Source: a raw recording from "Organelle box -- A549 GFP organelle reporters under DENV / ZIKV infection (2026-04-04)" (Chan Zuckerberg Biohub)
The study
Live A549 human lung adenocarcinoma cells, each well carrying one GFP-tagged organelle marker, were imaged in 3D every 6 h on a spinning-disk confocal under three conditions: uninfected, Dengue virus or Zika virus.

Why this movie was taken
It is one of 9 uninfected control fields (well A1) for the LAMP1 line, a reference for 8 Dengue (A2) and 8 Zika (A3) fields; nobody chose it for what it shows. Left panel: GFP-tagged LAMP1, a lysosome marker, as a maximum projection that may not span the full cell depth, shown reduced in size, with gamma 0.7 and fixed contrast; the brightest parts can saturate. Right panel: the same field in label-free phase, one plane, reconstructed from brightfield. No channel reports infection, and the predicted nucleus and membrane channels are not shown. Scale 0.352 µm per pixel. Five frames, at 0, 6, 12, 18 and 24 h after the first; filming began a few hours after virus was added to the infected wells. Cells can move, divide or detach unseen between frames. Bleaching, drift and focus are uncorrected. Fields may overlap and are not independent replicates.

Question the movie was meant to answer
Without virus, do the LAMP1 signal (brightness, distribution) and the cells' number, shape and appearance change over 24 h, and if so how?

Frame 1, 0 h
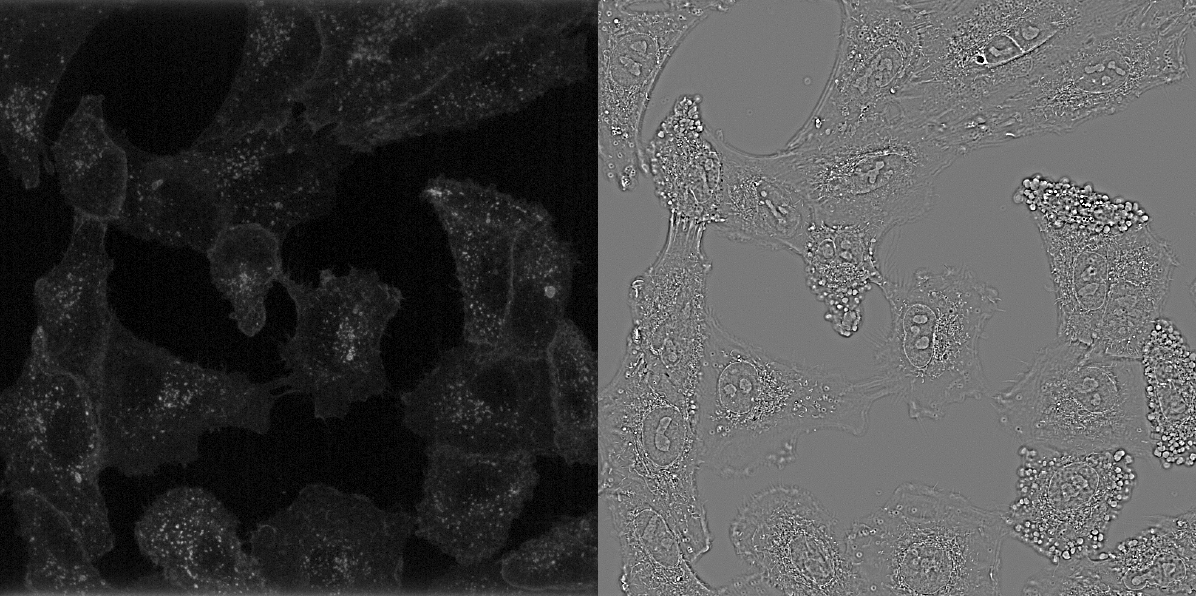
These A549 cells, derived from human alveolar epithelium, carry GFP-tagged LAMP1, a glycoprotein of the membranes of lysosomes and late endosomes. In other work, new LAMP1 leaves the Golgi and reaches lysosomes directly or by way of the plasma membrane. Dynein then draws lysosomes along microtubules toward the nucleus and kinesins carry them outward, so their distribution reflects nutrient state and traffic [PMC8938454]. With no virus here, the field tests how much the lysosomes and cells change on their own over 24 h.

At the start the culture is subconfluent: spread cells with clear nuclei and nucleoli cover about 70% of the field, in groups around open ground. LAMP1 marks many separate puncta. They cluster beside the nucleus in the two central spread cells but scatter through the rounder cell below them, whose puncta are also larger and brighter than most, so lysosome size and positioning already vary between neighbours. Faint LAMP1 cell outlines and haze suggest some LAMP1 at the surface or in unresolved compartments, possibly from overexpression. A large cell at the upper centre appears to hold two nuclei pressed together.

Several cells carry crowds of round, refractile bodies, about 2 µm across, mostly along their margins. Most lack matching bright LAMP1, which argues against simple swollen lysosomes. In one central cell faint LAMP1 rims the lobe that bears them, as expected if they are surface blebs; vacuoles or lipid droplets remain possible. Such stressed-looking cells therefore occur without virus.

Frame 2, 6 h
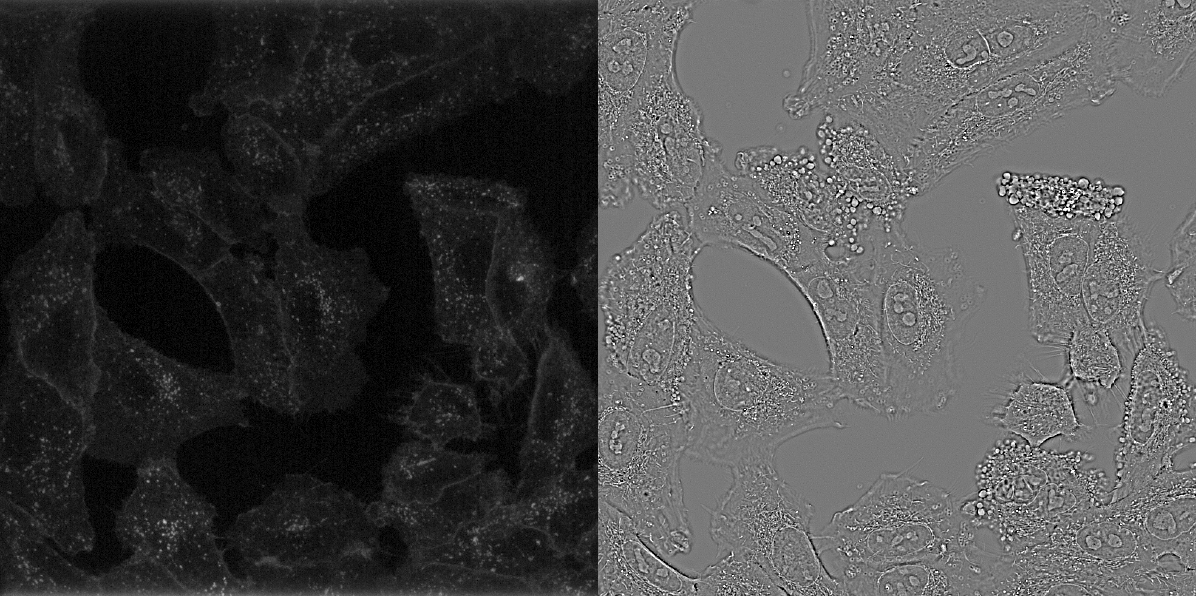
The culture stays motile and has probably begun to proliferate. On the right, two small, compact cells now occupy the ground held by one large spread cell at 0 h. Both are fringed with fine spikes that look like retraction fibres, neither shows a clear nucleus, and a short, thick link, out of focus, lies between their facing corners and could be an intercellular bridge. They are probably daughters respreading after an unseen mitosis; retraction or replacement by migrating neighbours could look similar. Both retain scattered LAMP1 puncta, as expected if lysosomes are partitioned between daughters.

The central spread cell keeps its juxtanuclear cluster, but its larger vesicles give way to finer puncta and a neighbour now abuts it. The brightest LAMP1 puncta across the field are about 15% dimmer; bleaching or focus could explain this.

The refractile bodies do not mark imminent death: the upper-right pair remains spread beside a persistent band of them. A faint LAMP1 line divides this band from the pair and bright puncta lie within it, so it is probably a separate, narrow cell covered in membrane blebs rather than a crowd of lipid droplets in its neighbours. The right-edge cell, if the same one, has spread and lost many of its bodies, suggesting that this state is reversible.

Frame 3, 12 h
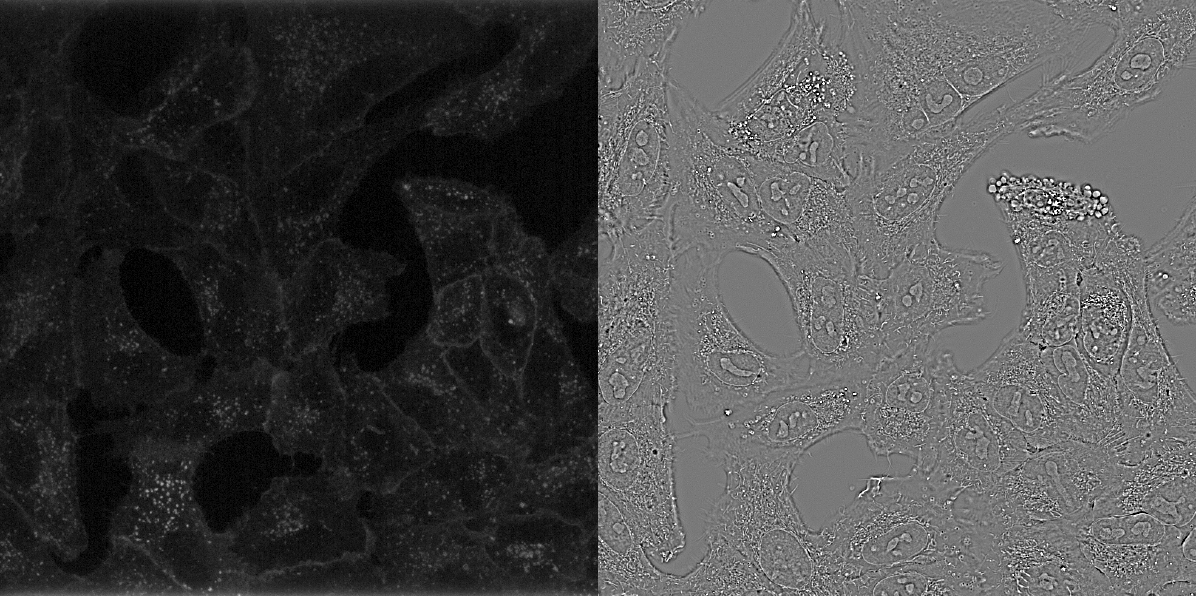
The cells are closing the open ground and joining into a more continuous sheet, by spreading, migrating and probably dividing; they now cover about 86% of the field. The two small spiky cells have given way to broad, flattened cells in contact with their neighbours. This fits the respreading daughters suggested at 6 h, though identities are uncertain across the gap. The oval opening on the left has roughly halved in area as surrounding cells advance.

LAMP1 outlines, seen on some borders from the start, are clearest on two compact cells in the right-hand cluster. This is probably surface LAMP1 stacking up in the projection where steep membranes meet, rather than a new lysosome pool. Puncta remain numerous, with no field-wide clustering. The lower-left cell that began with large, bright puncta still holds them, so lysosome size can differ lastingly between cells without virus.

The marginal bodies are gone from the lower-right group, where cells now lie flat. Recovery is likely, although shedding or cell replacement is possible. The upper-right band persists, and an oval nucleus now shows inside it, strengthening the case for a separate blebbing cell. Two other cells, one at upper left of centre and the right-hand one of the outlined pair, carry dense granules within the cell instead. In the right-hand cell a LAMP1 haze lies over the granules, so some could be lysosome-related.

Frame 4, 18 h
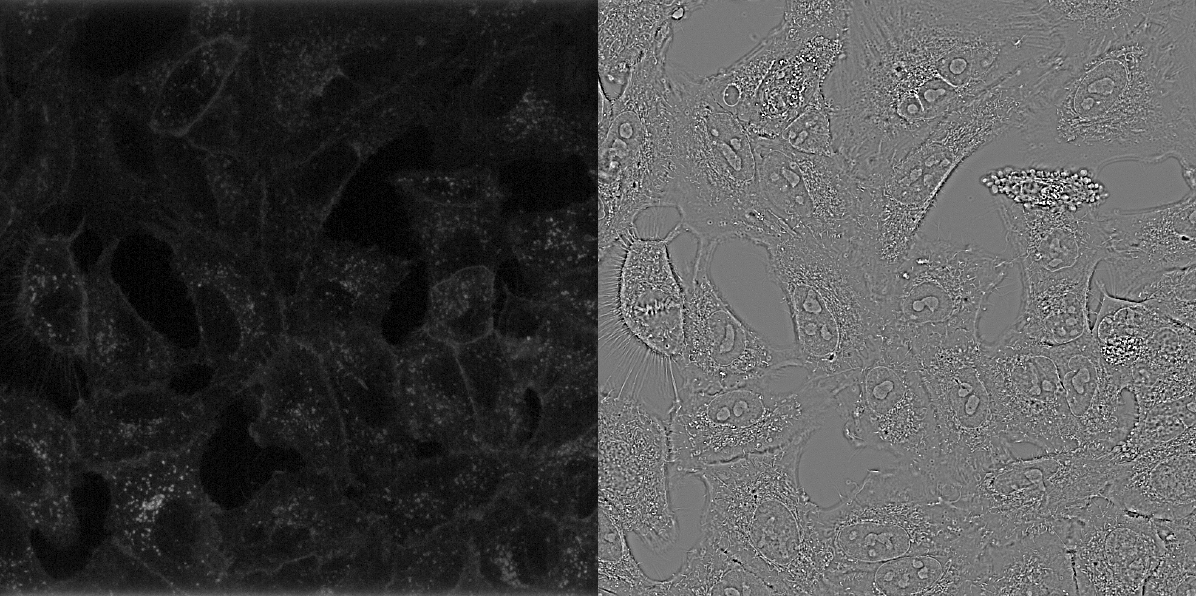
Proliferation is now directly visible: the cell near the left edge is in mitosis. Its nucleus has gone and a dense bar across its middle is almost certainly the metaphase plate. As it pulls in, its margin leaves long, radiating retraction fibres and opens gaps beside its neighbours. This strengthens the 6 h reading of spiky cells as recent daughters, without proving it. LAMP1 puncta lie on both sides of the plate, outside a clear zone where the spindle should be, and faint LAMP1 edges the cell, so lysosomes remain discrete vesicles that can be shared between daughters.

Elsewhere the sheet keeps closing. Cells at upper right have spread over most of the open ground, enclosing a smaller gap beside the band-bearing cell. One of the two outlined compact cells persists; the other, recognised by its dense granules, has probably shifted aside, leaving a gap between them.

The blebbed band persists at upper right, so recovery is not uniform. The granular cells at upper left of centre and on the right also persist. In the right-hand one the granules form a compact mass beside the nucleus under a bright LAMP1 haze, which favours lysosome-related bodies over surface blebs. The large-punctate cell at lower left has probably gathered its lysosomes beside the nucleus, but LAMP1 shows no field-wide shift in position.

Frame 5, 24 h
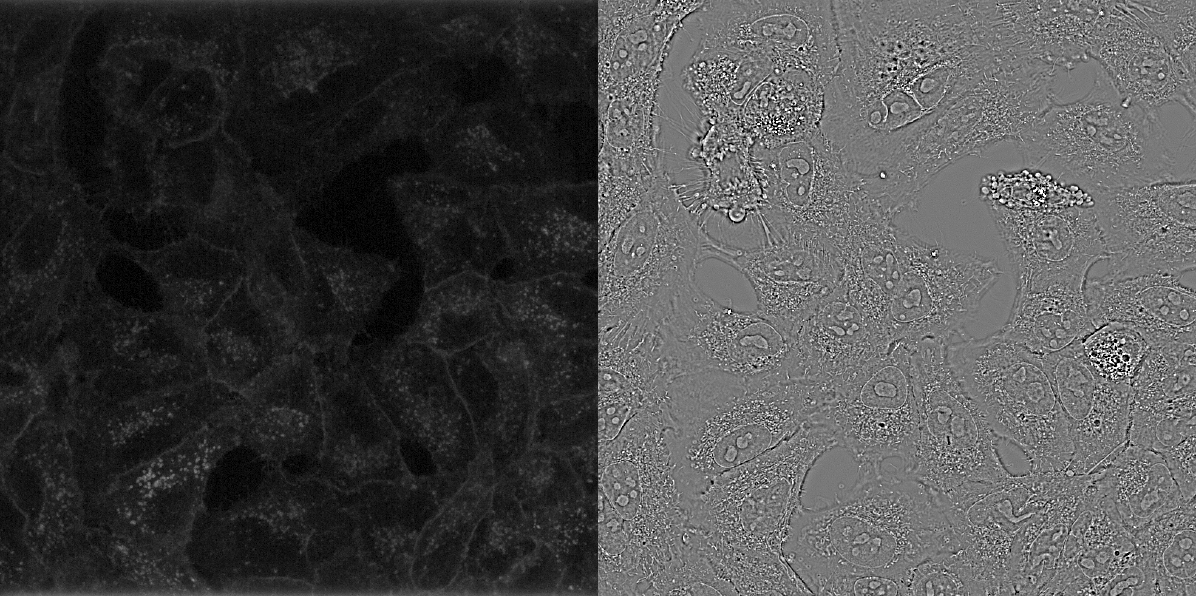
A second division is caught at a later stage. At upper left a cell that was spread at 18 h has pulled in, trailing retraction fibres and opening a gap beside it. Two ragged bars, most likely separated chromosome sets, face each other about 13 µm apart across a smooth, cleared zone, so this is almost certainly late anaphase. The blebs fit this stage: in other dividing cells they form mainly at the poles in anaphase, where the cortex softens [PMC8065111]. Its LAMP1 puncta are faint and lie outside the cleared zone. Injury is a less likely reading. The cell in metaphase at 18 h has probably finished dividing: flat cells with interphase nuclei now cover its place, though which are its daughters cannot be traced.

Neighbouring cells have narrowed the oval opening and closed the lower-left gap, and faint LAMP1 lines mark many borders, probably surface LAMP1 where membranes meet. Closure is not uniform: the gap beside the upper-right band has widened slightly. The band persists, and the right-hand granular cell is rounder and holds dark vacuole-like bodies.

The large-punctate cell has spread its tight cluster along the nucleus, so lysosome positioning can shift within hours. Over 24 h, uninfected cells become denser, covering about 95% of the field with roughly twice as many nuclei. LAMP1 shows no clear field-wide redistribution, but the brightest puncta are about a third dimmer than at 0 h while the diffuse signal falls only about 10%.

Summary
In these uninfected A549 cells, GFP-LAMP1 marks lysosomes and late endosomes, which are known to be moved along microtubules by dynein and kinesins. The movie shows lysosome patterns and the culture changing, not the motors. At 0 h, spread cells stood around open ground, and LAMP1 puncta were scattered in some and juxtanuclear in others. By 6 h, small spiky cells suggested recent division. By 12 h, spreading, migration and probable proliferation had joined much of the culture into a more continuous sheet. At 18 h a cell stood in metaphase, with puncta on both sides of its plate and long retraction fibres. By 24 h, interphase cells covered its place, and a second cell at upper left was almost certainly in late anaphase, blebbing and trailing retraction fibres. The sheet was denser, although gaps remained. Marginal refractile bodies disappeared from most cells but persisted in one upper-right band, while two cells carried dense internal granules from 12 h. One lower-left cell apparently clustered its large lysosomes at 18 h and loosened them by 24 h.

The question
The movie answers this partly. Cells clearly change: they cover about 70% of the field at 0 h and 95% at 24 h, and recognisable nuclei, counted by eye, roughly double from about 23 to 45. Divisions are seen at 18 and 24 h; migration across the field edges may add to the rise. Ground area per nucleus falls, so cells crowd rather than simply spread. Cells with marginal blebs are fewer by 24 h, without uniform recovery. LAMP1 stays punctate in all five frames, with no clear field-wide clustering. Border outlines, present on some cells from 0 h, become more widespread, probably because more membranes meet. The brightest puncta dim by about a third, while the typical signal over cells falls only about 10%. A neighbouring field of the same well does not dim, so bleaching alone is an unlikely explanation; slight blurring, thinner cells or real change in LAMP1 could contribute. One control field cannot give the range of normal variation, and it includes no infected cells for comparison.

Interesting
1. The upper-right refractile band persists for 24 h while its neighbours remain spread. A faint LAMP1 border, its own puncta and an oval nucleus visible from 12 h suggest a separate, narrow, blebbing cell. Confidence is moderate for a separate cell and low for why it blebs. Membrane, lipid-droplet and viability dyes with frequent 3D imaging would test this.

2. A large cell at the upper centre appears to contain two closely apposed nuclei at 0 and 6 h and three from 12 h, with a LAMP1 cluster over dark vacuole-like bodies by 24 h. Failed cytokinesis, nuclear lobing, senescence or overlapping cells could explain this; the third nucleus may have been out of focus earlier. Confidence is moderate for several nuclei and low for cause. Nuclear and membrane labels, DNA content and senescence markers would test it.

3. The lower-left cell, followed by its position and mottled nucleus, has larger, brighter puncta than most cells throughout the 24 h, about 1.3 to 1.5 times as bright. It may have enlarged lysosomes, higher LAMP1-GFP expression or clustered vesicles. The difference is clear, but its cause is uncertain. Endogenous LAMP1 staining, acidity and protease probes, and faster tracking would help.

